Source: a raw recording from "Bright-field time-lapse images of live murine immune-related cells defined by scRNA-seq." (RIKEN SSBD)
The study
Single live mouse cells were filmed without labels, then isolated by an automated cell picker and profiled by single-cell RNA sequencing, which gave each cell its type. One set covers three cell lines (T cell, leukemia, hematopoietic progenitor); the other covers primary blood CD4+ T, CD8+ T and B cells.

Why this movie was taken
It is one of many such recordings, made to pair each cell's bright-field images with its sequenced type. This cell was assigned to the T cell line; the three lines were probably imaged as a mixture (inferred from the file name). Greyscale transmitted light, Nikon Ti2-E, 20x objective, one focal plane; brightness is optical contrast and depends on focus, not a reporter. 30 frames, 1 min apart, 0 to 29 min. The field is a 32 x 32 µm crop, enlarged 4x to 400 x 400 pixels (0.08 µm per pixel as shown), with fixed contrast. The crop appears to be re-centred on the cell in each frame, so travel across the dish cannot be read. No treatment or control is recorded; medium, temperature and substrate are unknown.

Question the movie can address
What do the outline, size and internal texture of this cell look like over 29 min, and do they change?

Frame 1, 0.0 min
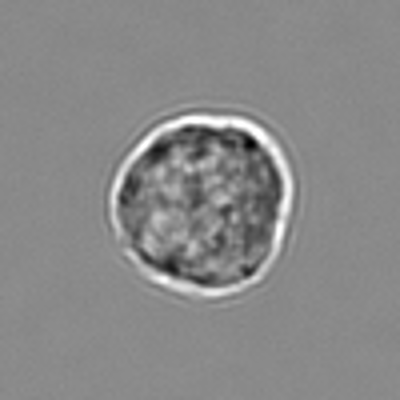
A single cell of a mouse T cell line sits rounded and apparently unattached to neighbours, its shape set by a contractile actin-myosin cortex beneath the plasma membrane working against the pressure of the cytoplasm. Lymphocytes in general can loosen that cortex locally to bleb, or polymerise actin to push out a leading edge, polarise and crawl. At roughly 13 to 14 µm across, this cell is much larger than a resting blood T cell (about 6 to 8 µm; human naive T cells average about 209 µm³, or 7.4 µm if spherical [PMC10225623]), as expected for a cycling line that keeps making protein and membrane.

The cell now looks intact and unpolarised: its refractile border runs almost all the way round, fading only at one short stretch on its lower left flank, and no uropod or lamellipod extends from it. The outline is slightly angular, with flattened stretches and a shallow dent, so cortical tension is probably a little uneven. Inside, small patches differ in refractive index, probably organelles, vesicles and chromatin seen in overlap; no nuclear boundary can be drawn with confidence, and the darkest spots lie just under the membrane, where focus also affects contrast.

The recording asks whether this outline, size and texture hold or change over 29 min, as a visible counterpart to the cell's transcriptome.

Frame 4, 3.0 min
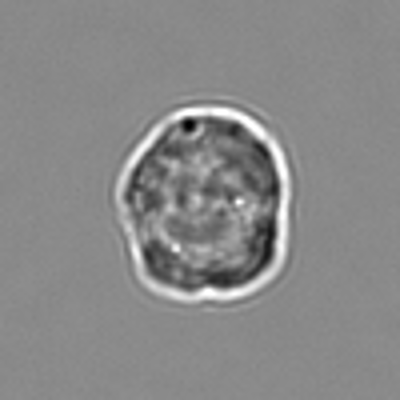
The T cell is actively remodelling its cortex while its contents turn counterclockwise. By 1 min its upper left flank had become ruffled, with a weak, broken border. By 2 min that flank had largely smoothed over while the lower right edge buckled, and now the border is continuous again, with a concave left flank and a small notch at the lower end. The cell has lengthened by about 7% and its apparent area has grown by about 5%. Local actomyosin contraction and membrane bulging, resealed by new cortical actin within a minute or so, would probably explain the changing outline. No stable leading edge or uropod has formed, and nothing indicates division.

Inside, a dark, ringed body beneath the upper membrane and a bright granule on the right shift counterclockwise, if they are the same bodies between frames, and between 2 and 3 min both move through nearly the same angle, about 18°. The rest of the texture turns in the same sense, by roughly 10 to 25° a minute. They are probably vesicles or lipid droplets, carried as the cell rolls or spins in place. The indentations do not clearly follow, so the cortex must also be reshaping as it turns.

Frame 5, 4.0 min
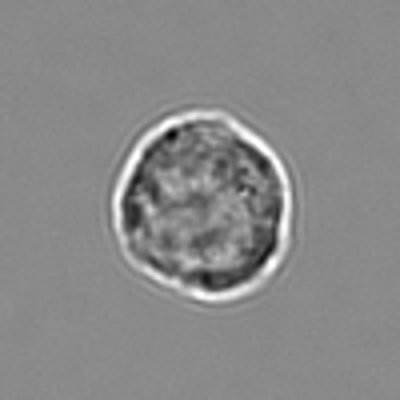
The T cell has relaxed the two indentations it held a minute ago and is rounder: its left flank bulges out where it was concave, and the lower notch has opened. At the same time the lower left flank has drawn in and flattened, and the upper right has straightened below a slight shoulder. Cortical tension is therefore probably shifting around the cell, with actomyosin contracting in one place as it relaxes in another. These dents last only about a minute, and still no leading edge or uropod has stabilised.

The dark body under the upper membrane has moved about 1.5 µm further counterclockwise, and the right granule, if the small dimmer spot is the same one, has shifted upward in the same sense. A faint kink at the lower left, if it is what remains of the notch, lies in the opposite direction, so the dents seem to be remade rather than carried by rolling. Both granules' lost brightness more likely reflects movement out of focus than their disappearance.

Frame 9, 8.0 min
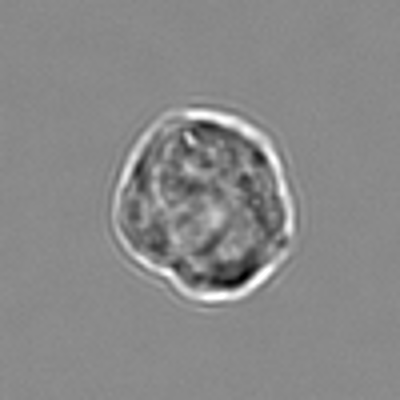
The T cell now holds one cortical fold for several minutes while the rest of its outline keeps changing. A shallow dent appeared in the lower edge at 5 min, sharpened into a notch at the lower left by 6 min, and is still there, so not every dent is as brief as the earlier ones. Sustained local actomyosin contraction probably keeps it drawn in, with cytoplasmic pressure rounding out the blunt lobe beside it, although an overlapping membrane fold could look similar.

Elsewhere, the lower right edge bulged into a corner at 6 min and partly drew back, and the upper left flank has since straightened. Cell size is about the same, and a one-sided notch does not indicate division.

The dark body under the upper membrane stopped its counterclockwise drift and by 6 min had gone back about 10° the other way, then could no longer be followed with confidence. The fold and the overall outline moved clockwise by about the same angle in that minute, so the whole cell probably rocked back a little, carrying cortex and contents together. Steady rolling in one direction is therefore unlikely over these minutes, and since 6 min no further turn of the contents can be made out.

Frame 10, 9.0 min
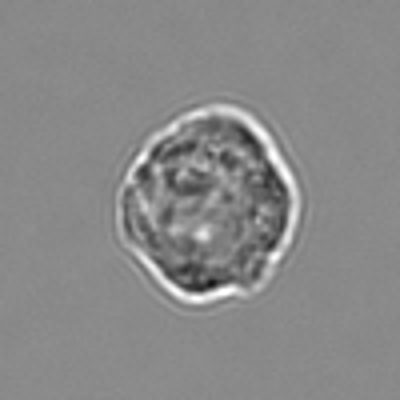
The T cell has released the fold it held since about 5 to 6 min and drawn in its cortex elsewhere. The lower left flank is now nearly straight, while a new notch cuts into the lower edge farther right. Beside it, a lobe 3 to 4 µm wide bulges out with a thin, weak border. This could be a small bleb, where cytoplasm pushes out membrane that the actin cortex holds less firmly, or a ruffle. Its mottled interior does not look like a fresh, organelle-free bleb, and a tilted or out-of-focus edge could also weaken the border.

The upper left flank has become wavy and the left side now bulges between two shallow dents, so probably several cortical patches changed tension within this minute. Cell size is about the same, with no stable front or uropod.

The bright granule under the upper membrane is no longer distinct, and much of the internal texture has rearranged. To become the new notch, the old one would have had to travel some 40 to 50° round the cell, about 5 to 6 µm, and neither the outline nor the contents show a counterclockwise turn of that size. The notch is therefore probably a newly made fold, although one-minute sampling leaves some doubt.

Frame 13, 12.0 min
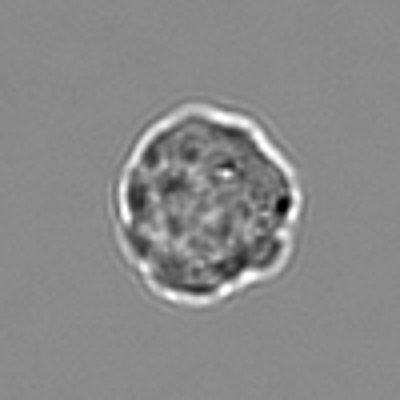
The T cell keeps deforming its cortex without settling into a front and rear. Within a minute it largely flattened the thin-bordered lobe and drew its right flank to a blunt corner, which sharpened by 11 min. The lower notch beside the old lobe did not vanish: it stayed as a shallow dent at 10 min and deepened by 11 min. By 12 min it had spread into two indentations, one either side of a new lobe about 4 µm wide at the lower right. Cortex there is probably being repeatedly weakened and re-tightened by actomyosin. The first lobe's quick loss would suit a bleb or a ruffle, and the new one again has mottled contents.

A bright granule with a dark side returned to view near the upper membrane by 10 min and then edged rightward, while a dark body on the right moved about 1.5 µm out to the membrane, then slightly upward along it. From 11 to 12 min the outline and most of the internal texture turn counterclockwise together by about 20°, so the cell as a whole has probably rolled or spun in place, carrying the dark body and lower indentations with it. The granule goes against that turn, if it is the same body, so local flow or tilt must act on it as well. Overall size is about the same.

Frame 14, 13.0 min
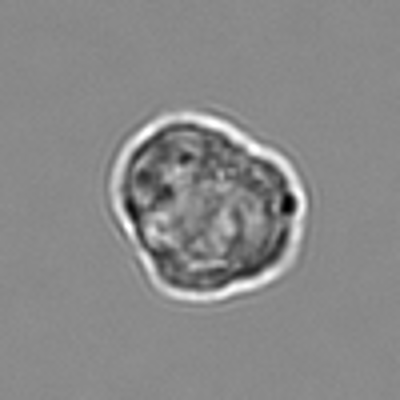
The T cell has absorbed its lower right lobe into a broader bulge, rather than pulling it back as it did the lobe at 9 min. The lobe's outer edge stays about where it was, while the indentation above it fills out and the one below becomes shallower. The cortex there has probably relaxed or been rebuilt under the expanded membrane. Meanwhile the upper right and lower left flanks draw in, leaving the cell slightly wider and shorter with little apparent change in area. This fits contraction in some cortical patches displacing cytoplasm toward others, still without a stable front or rear.

The dark body on the right remains against the membrane, whereas the bright granule near the top is no longer distinct. Several dark spots on the upper left shift slightly counterclockwise, if they are the same ones, so the contents are not turning together. A thin bright line near the lower edge could be a membrane fold or an organelle boundary. The smoother interior and thicker border may partly reflect a focus change.

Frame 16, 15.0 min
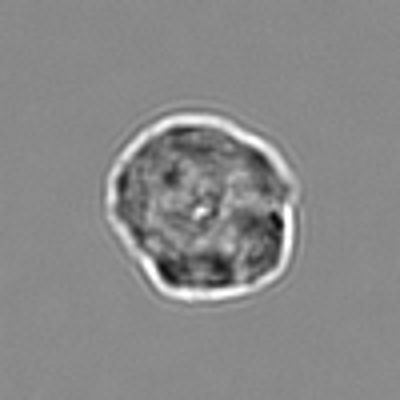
The T cell stays angular but changes which way it is stretched, so its cortex keeps redistributing tension without building a lasting front or rear. By 14 min it has lengthened from top to bottom, with a pointed lower end and a weak, broken left border. A minute later that border is continuous, the lower end has flattened and the cell is about 6% shorter from top to bottom. It has not rounded up: the lower left flank is now straight, and the cell is drawn out diagonally between upper left and lower right, with its longest dimension unchanged. The weak border now lies on the right flank, where the edge forms a small step, probably a ruffle or fold with new cortical contraction below it, though a tilted edge could look similar.

The bright granule with a dark surround stands out clearly by 14 min and has moved about 2.3 µm down and left by 15 min, ending near the cell centre. A dark spot on the upper left may shift in parallel, while the dark body on the right only slides slightly down beside the membrane. The texture as a whole turns by only a few degrees in that minute, so in-plane rotation cannot account for the granule. Internal flow could move it, and so could the cell rolling out of plane.

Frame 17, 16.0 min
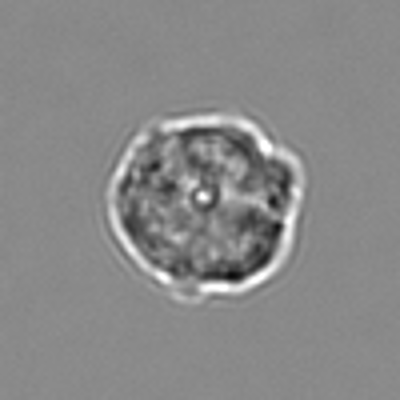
The T cell is now pushing out its surface in two places at once. On the right flank, where the border was weak and stepped a minute ago, a lobe about 5 µm wide bulges between two indentations. The cortex there had probably already loosened, letting cytoplasm push in while actomyosin held the lobe's edges. Its spotted contents suggest that organelles or granules entered it, or that it overlaps the cell body. The second, at the lower edge, is only 2 to 3 µm wide, with a thin border and smooth interior. It looks more like a fresh bleb than the earlier lobes did, although a small ruffle is possible. The flattened lower left flank has rounded out, so tension has probably eased there too.

The central granule has moved back up by about 1.3 µm, which argues against steady rolling in one direction. Its even dark ring suits a compact refractile body, perhaps a lipid droplet, nearer focus. A bright line from there to the right-hand notch may be a membrane fold.

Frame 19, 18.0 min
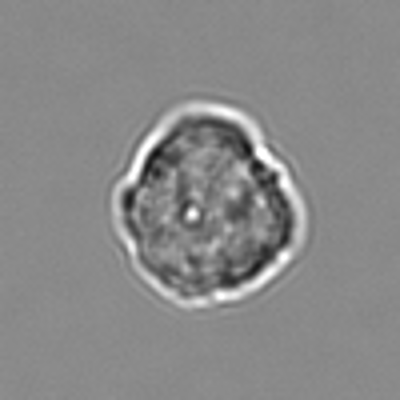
The T cell has smoothed out both protrusions, then drawn in its cortex on opposite flanks. By 17 min it is compact and nearly round: the right lobe is absorbed, and the lower bulge has gained a thicker, continuous border, as expected if new actin cortex forms beneath a bleb, though a flattened ruffle would look similar. A weak step opens on the left flank. By 18 min that step has become a notch above a small bulge, the upper right flank is indented again, and the cell has lengthened from top to bottom by over 10% within the minute, while its apparent area grows by about 5%. Actomyosin contraction at both flanks probably squeezed cytoplasm into the rounded upper dome. This shallow, brief waist is not evidence of cytokinesis, nor yet of a stable front.

The central granule has shifted about 1.5 µm down and left relative to the cell since 16 min, while dark bodies on the right moved up along the membrane. Both fit a partial counterclockwise turn, but the right notch reappears near its old place, so internal flow or renewed local folding may contribute.

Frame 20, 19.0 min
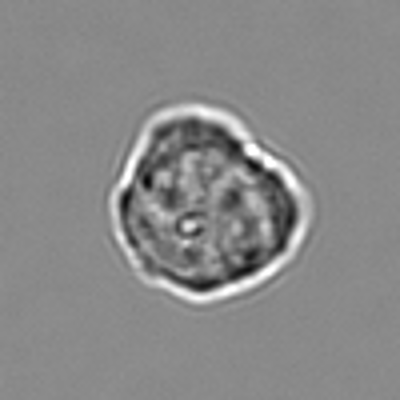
The T cell keeps its upper right fold while loosening the left half of its brief waist. The left notch has softened to a shallow shoulder, so tension there has probably eased. The upper right cortex stays drawn in along a longer, flatter stretch and the lower left flank has also pulled in, leaving a blunt lower point. The cell has shortened and widened by about 4% each with little change in apparent area, as expected if cytoplasm is pushed sideways into the broader right shoulder. The waist's one-sided relaxation further argues against cytokinesis.

The right fold has shifted about 1 µm counterclockwise, as have a dark spot on the left and probably a dark patch on the right, which strengthens the case for a small partial turn. The central granule moved down by about 1 µm, more than such a turn would carry something so near the centre, so local flow or tilting probably adds to it. Its stretched, partly open ring could mean a second body overlaps it, or a change of focus.

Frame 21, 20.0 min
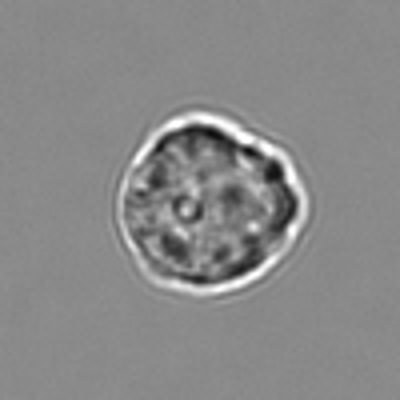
The T cell has let its cortex become more even and rounded up. The shoulder on the left flank is gone, the blunt lower point has broadened into a curve, and the upper right fold has opened to a shallow flat stretch. Length falls by about 7% and width by about 4 to 6%, so the apparent area shrinks by 8 to 10%, more than in any minute before. Because volume need not change in a minute, the cell probably thickened out of plane as tension spread round the cortex, though focus could also narrow the outline. A blunt right corner remains, with a new dark body beneath the membrane above it, perhaps a fold or displaced vesicle.

What is left of the fold has moved about 1.5 µm farther counterclockwise, and the internal texture as a whole follows it, turning by about 10 to 15°. The central granule nevertheless moved up by about 1.3 µm, in the opposite sense. The cell is therefore probably turning, but rigid in-plane turning cannot explain it all; local flow or tilting must act on the granule too. The granule's rounder, nearly closed ring again suits one compact refractile body and weakens the overlap idea.

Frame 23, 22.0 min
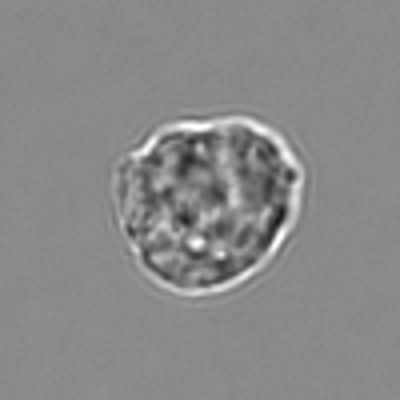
The T cell has again loosened its cortex on one flank after a briefly even outline. By 21 min its right corner had rounded into a smooth shoulder beside a firmer upper right fold. By 22 min a broad, low lobe, about 6 µm long, bulges from the left flank below a sharp step, its border thin and weak. Cortical actin there is probably sparse or detached, letting cytoplasm push out, but fine mottling inside also suits a ruffle, and a tilted edge could look similar. Overall size is about the same, without a stable front.

The cell also goes on turning: its outline and internal texture both rotate counterclockwise, by roughly 10° and then by 15 to 20° in successive minutes. The dent now at the top is therefore probably the old upper right fold carried round. The central granule, about 2 µm lower by 21 min and then 1 µm down and right, now moves in the same sense, as does the dark patch beside it, which shifted up and left by 21 min. A second, smaller bright granule lies about 2 µm to its right. A pale streak entering the cell near that dent may be a surface crease. The granule's change from ringed to solid and bright probably means it changed height relative to focus, so some out-of-plane rolling remains possible.

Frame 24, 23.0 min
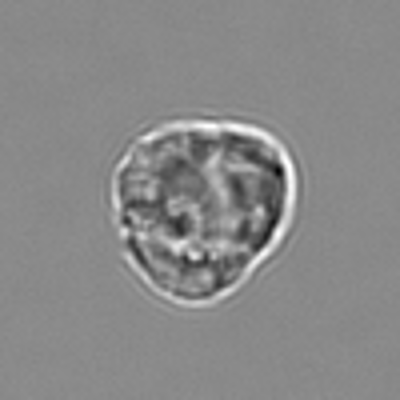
The T cell has absorbed its left lobe into a smoother flank while squeezing its lower end into a blunt point. The lobe's outer limit barely moves. Instead the step above it fills out, and its border becomes clearer though still thin, as expected if new actin cortex is forming beneath the expanded membrane. A flattened ruffle or a change of tilt could look similar. A small break remains at the lobe's lower margin. Opposite, the lower right flank has drawn in slightly, so actomyosin there probably pushed cytoplasm downward: the cell is about 4% longer and 3% narrower, with little change in apparent area.

The large bright granule moves down and slightly right by nearly 1 µm but keeps its distance from the lower membrane. The texture is otherwise the best preserved so far and turns only 6 to 9° counterclockwise, so the turning has slowed, and the granule probably shifted partly with it and partly with the deforming cytoplasm. The smaller granule is still faintly visible to its right. The pale streak persists and has gained a side branch, although the dent above it has nearly flattened to a faint seam. A surface crease remains possible, but so does an internal boundary.

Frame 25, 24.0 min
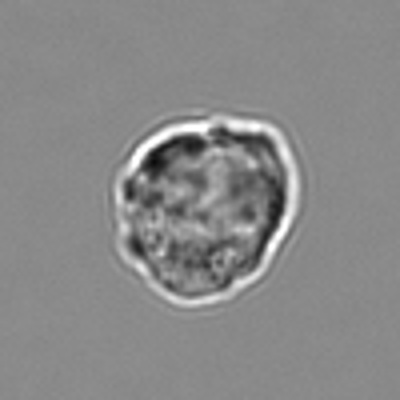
The T cell has re-formed the fold in its upper cortex while relaxing the squeeze on its lower end. The faint seam at the top is now a sharp step with a dark body beneath it, probably membrane tucked in or overlapping where actomyosin has contracted again. The lower right flank has filled out, leaving only a small dent nearer the bottom, and the blunt point has broadened. The left flank, where the lobe was absorbed, is weakly bordered and finely scalloped, so its cortex is probably still being rebuilt. Overall size is nearly unchanged, with no stable front.

The large bright granule is no longer distinct. A small dark-centred ring lies about 2 µm to its right, within about 0.5 µm of where the second, smaller granule lay a minute ago, so it is more likely that body at another height than the large one. The seam stayed put and the texture barely turned, so the counterclockwise rotation has paused. The pale streak persists, shortened and without its side branch. The thicker border and darker margin suggest a height or focus change, so the altered texture need not mean new organelles.

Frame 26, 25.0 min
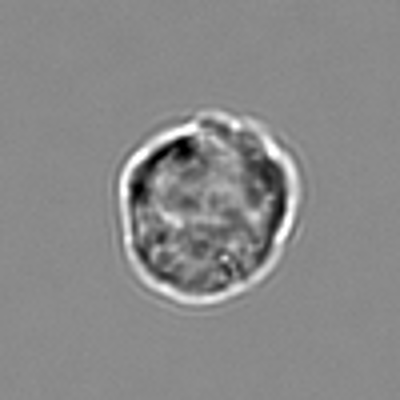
The T cell has firmed its left flank while its upper cortex gives way. The scalloped left border is now smooth and continuous, as expected if actin cortex has re-formed there, and the lower right dent has filled out. At the upper fold, a cap about 3 to 4 µm wide but under 1 µm high has pushed out, with a thin border. Next to it the upper right shoulder has drawn in and its border is weak and broken. Contraction there probably drove cytoplasm through cortex already disturbed at the fold, making a small bleb. The cap's dark contents would also suit a ruffle or overlapping membrane. Overall size is about the same, with no stable front.

A bright granule now sits within about 0.7 µm of where the dark-centred ring was, supporting the idea that both are one body at different heights. The pale streak has lost its earlier form, so a lasting internal boundary seems less likely. A smoother central zone, edged below by bright lines, could be the nucleus, but its outline is incomplete.

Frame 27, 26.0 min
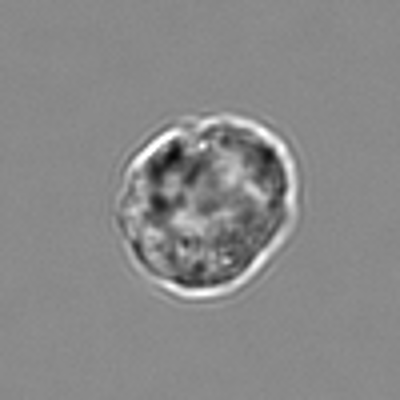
The T cell has sealed the cap on its upper cortex but lost the firm border on its left flank. The cap has merged into a smooth upper right shoulder with a thick, continuous border, as expected if actin cortex re-formed beneath a bleb, though a flattened ruffle would look similar. The fold at its left margin stays in place and has deepened into a notch, probably under continued actomyosin contraction.

On the left, a weakly bordered, mottled bulge extends only about 0.5 µm outward, while dark patches that lay against the membrane now appear up to 2 µm inside it. Cortex there has probably loosened or ruffled again, though tilt could also separate them. The lower right flank has flattened, and the cell is about 6% shorter at similar width, with about 6% less apparent area, without a stable front.

The contents and the outline now move differently. The texture of the cell body matches its earlier pattern best after a counterclockwise turn of about 18°, while the upper notch and the lower bright granule stay nearly in place. The cytoplasm has therefore probably slipped past a cortex that held its position, or the cell has tilted, rather than the whole cell rolling as one body. The smoother central zone persists, but its edge is still too incomplete to identify as the nucleus.

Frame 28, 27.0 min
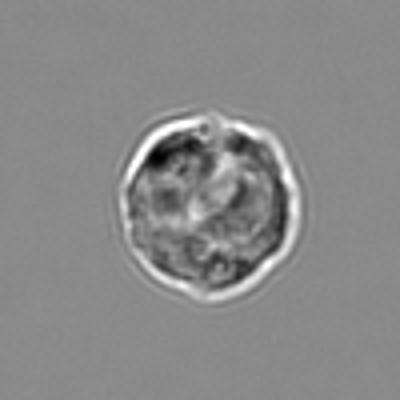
The T cell has firmed its left flank again and opened the notch in its upper cortex. The weak, mottled bulge on the left has become a smooth, nearly continuous border, as expected if actin cortex re-formed beneath it, although settling of a ruffle or tilt could look similar. The notch has given way to a low, weakly bordered peak about 2 µm farther right, with a small dark body beneath it. Actomyosin there has probably relaxed enough for a small bleb or membrane fold to push out. Meanwhile the upper right shoulder has drawn in, and the flat lower right flank has filled out around a shallow dent. The cell regains about 5% of apparent area, most of what it lost a minute ago, with no stable front.

The lower granule, if it is the small ringed body now seen there, moved by less than 1 µm. The texture turns only about 6° counterclockwise, opposite to the peak's shift, so the peak is probably a new bulge and not the notch carried round. A pale streak again runs inward from the top and crosses the smoother central zone, which weakens the case for that zone being the nucleus, though a focus change could also alter its texture.

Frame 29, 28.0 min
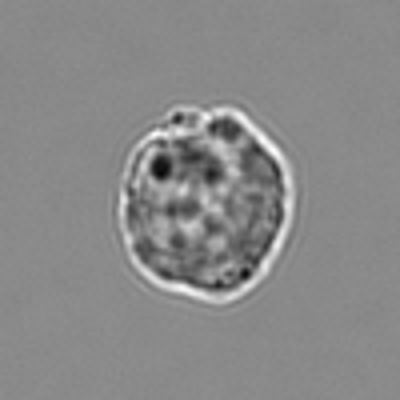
The T cell has pushed out its upper cortex in two adjoining bulges, turning the low peak of a minute ago into a clear double protrusion. The left one, about 3 to 4 µm wide and under 2 µm high, has a thin, weak border, and a bright line continues the cell's outline beneath it. This suits a bleb, with membrane lifted off a cortex left behind, but the small dark bodies inside could equally mean a ruffle or folded membrane. The right bulge has a firm outer border and a dark body under it, so its cortex is probably intact or already rebuilt. The straightened upper right and lower right flanks probably supplied the squeeze: the cell is about 4% longer, without a stable front.

A dark patch beneath the upper left membrane now appears as a distinct round body nearly 2 µm across, about 1 µm farther in, perhaps a vesicle or droplet. The lower ringed granule, if it is the same body, moves about 1 µm outward until it lies close to the lower right membrane beside a small dark body. The texture as a whole shows no net turn in this minute, so local flow or deformation probably moved the granule. The smoother central zone has become mottled, so it was probably not a nuclear outline, though focus may contribute.

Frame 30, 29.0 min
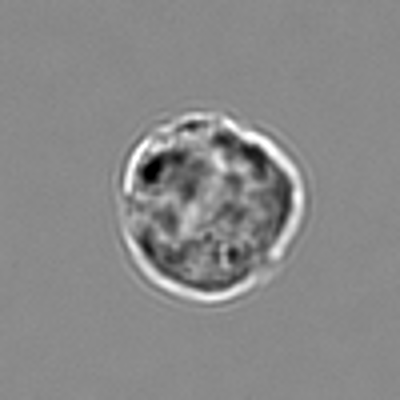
The T cell has flattened its double protrusion into a smoother upper dome while loosening its cortex on two other flanks. The bright line beneath the left bulge has broken up, as expected if the old cortex there is being dismantled while new actin forms under the lifted membrane. The border is still thin, so a collapsed ruffle remains possible. The upper right has filled out around a small dent, leaving the cell about 4 to 5% shorter and 2 to 5% wider at similar area.

The border now fades on the left flank and lower right, where a faint low bulge suggests freshly detached membrane, though tilt could look similar. The internal texture has turned about 10 to 20° counterclockwise again, and the round upper left body, now elongated and perhaps overlapping another, shifts in that sense. Beside the lower right gap, the lower granule and its dark neighbour, if the same bodies, moved about 2 µm inward, which the turn alone would not do, so local flow or tilt contributes.

Over 29 min, outline and texture changed minute by minute while apparent area stayed within about 9% of its average, without division or a lasting front.

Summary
This mouse T-line cell keeps a rounded body through a contractile actomyosin cortex that resists cytoplasmic pressure. Local imbalance between the two probably drives the repeated reshaping seen here; neither actin nor myosin was labelled. Indentations at 3 min relaxed by 4 min, whereas a lower fold lasted from about 5–6 to 8 min, and the notch that replaced it at 9 min persisted to 11–12. Lobes bulged at 9, 12 and 16 min and were flattened or absorbed within one or two minutes. Bleb expansion takes about 10–30 s and retraction 1–2 min in other cells (PMC4632591), so blebbing fits, although ruffles could look similar. A shallow waist at 18 min was gone by 20 min, so it was not division. The left flank then bulged (22 min), firmed (25), loosened (26) and firmed again (27), and a double upper bulge at 28 min flattened by 29. The cell also turned as it reshaped. Its texture rotated counterclockwise in most minutes where rotation can be measured, by up to about 25° a minute, with a brief reversal at 5–6 min. From 18 to 25 min the upper right fold travelled some 70° round to the top as the texture turned by a similar amount. No lasting front or uropod formed.

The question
The movie answers this partly. Outline is clearest: the cell is rounded but changes minute by minute, from slightly angular (0 min) to lobed (12), waisted (18), blunt-pointed (19), scalloped (24) and rounded with a weak, broken border (29). Size is fairly steady, roughly 13–15 µm across. Length or width can change by up to about 12% in a minute (17–18 min). Apparent area stays within about 9% of its average, is slightly larger from 9 to 19 min, and drops most sharply, by 8–10%, at 19–20 min; a single plane gives no volume. Texture stays mottled while its pattern both turns and rearranges. Focus and tilt prevent a firm reading of organelles or nucleus. One cell cannot show what typifies the T line: another T-line cell in this dataset stays almost perfectly round over the same 29 min, while a third elongates and carries a thin, tail-like extension.

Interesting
1. Some bulges are absorbed rather than pulled back: the lower right lobe (12–13 min) and left lobe (22–23 min) kept their outer limits. Cortex may re-form beneath expanded membrane. Confidence is high for the shape change, moderate for the mechanism. Image F-actin and membrane every few seconds, with and without inhibition of myosin II or Arp2/3, whose partial loss makes primary T cells bleb (PMC7028084).

2. The border is weaker on the left and lower left in nearly every frame, not only when that flank bulges, and it stays there while the contents turn. A single poorly anchored patch of cortex carried round with the cell would not do that. A lasting tilt, contact with the dish or uneven illumination there is likelier, although two other recordings, one from the same plate, show no such side. Confidence is high for the persistence, low for its cause. Fixed surface landmarks in 3D and an ezrin label would separate these.

3. The cell turns counterclockwise, but granules do not always follow: the bright one moved 2.3 µm at 14–15 min when the texture hardly turned, and against the turn at 19–20. At 25–26 min the contents turned about 18° while the outline held. Confidence is moderate to high for turning, low for its cause: cortical activity, crawling on the dish or fluid drift. Beads on the surface, a lipid dye and fast z-stacks, with myosin inhibition and fixed cells as controls, would tell active turning from drift and cytoplasmic flow from rolling.

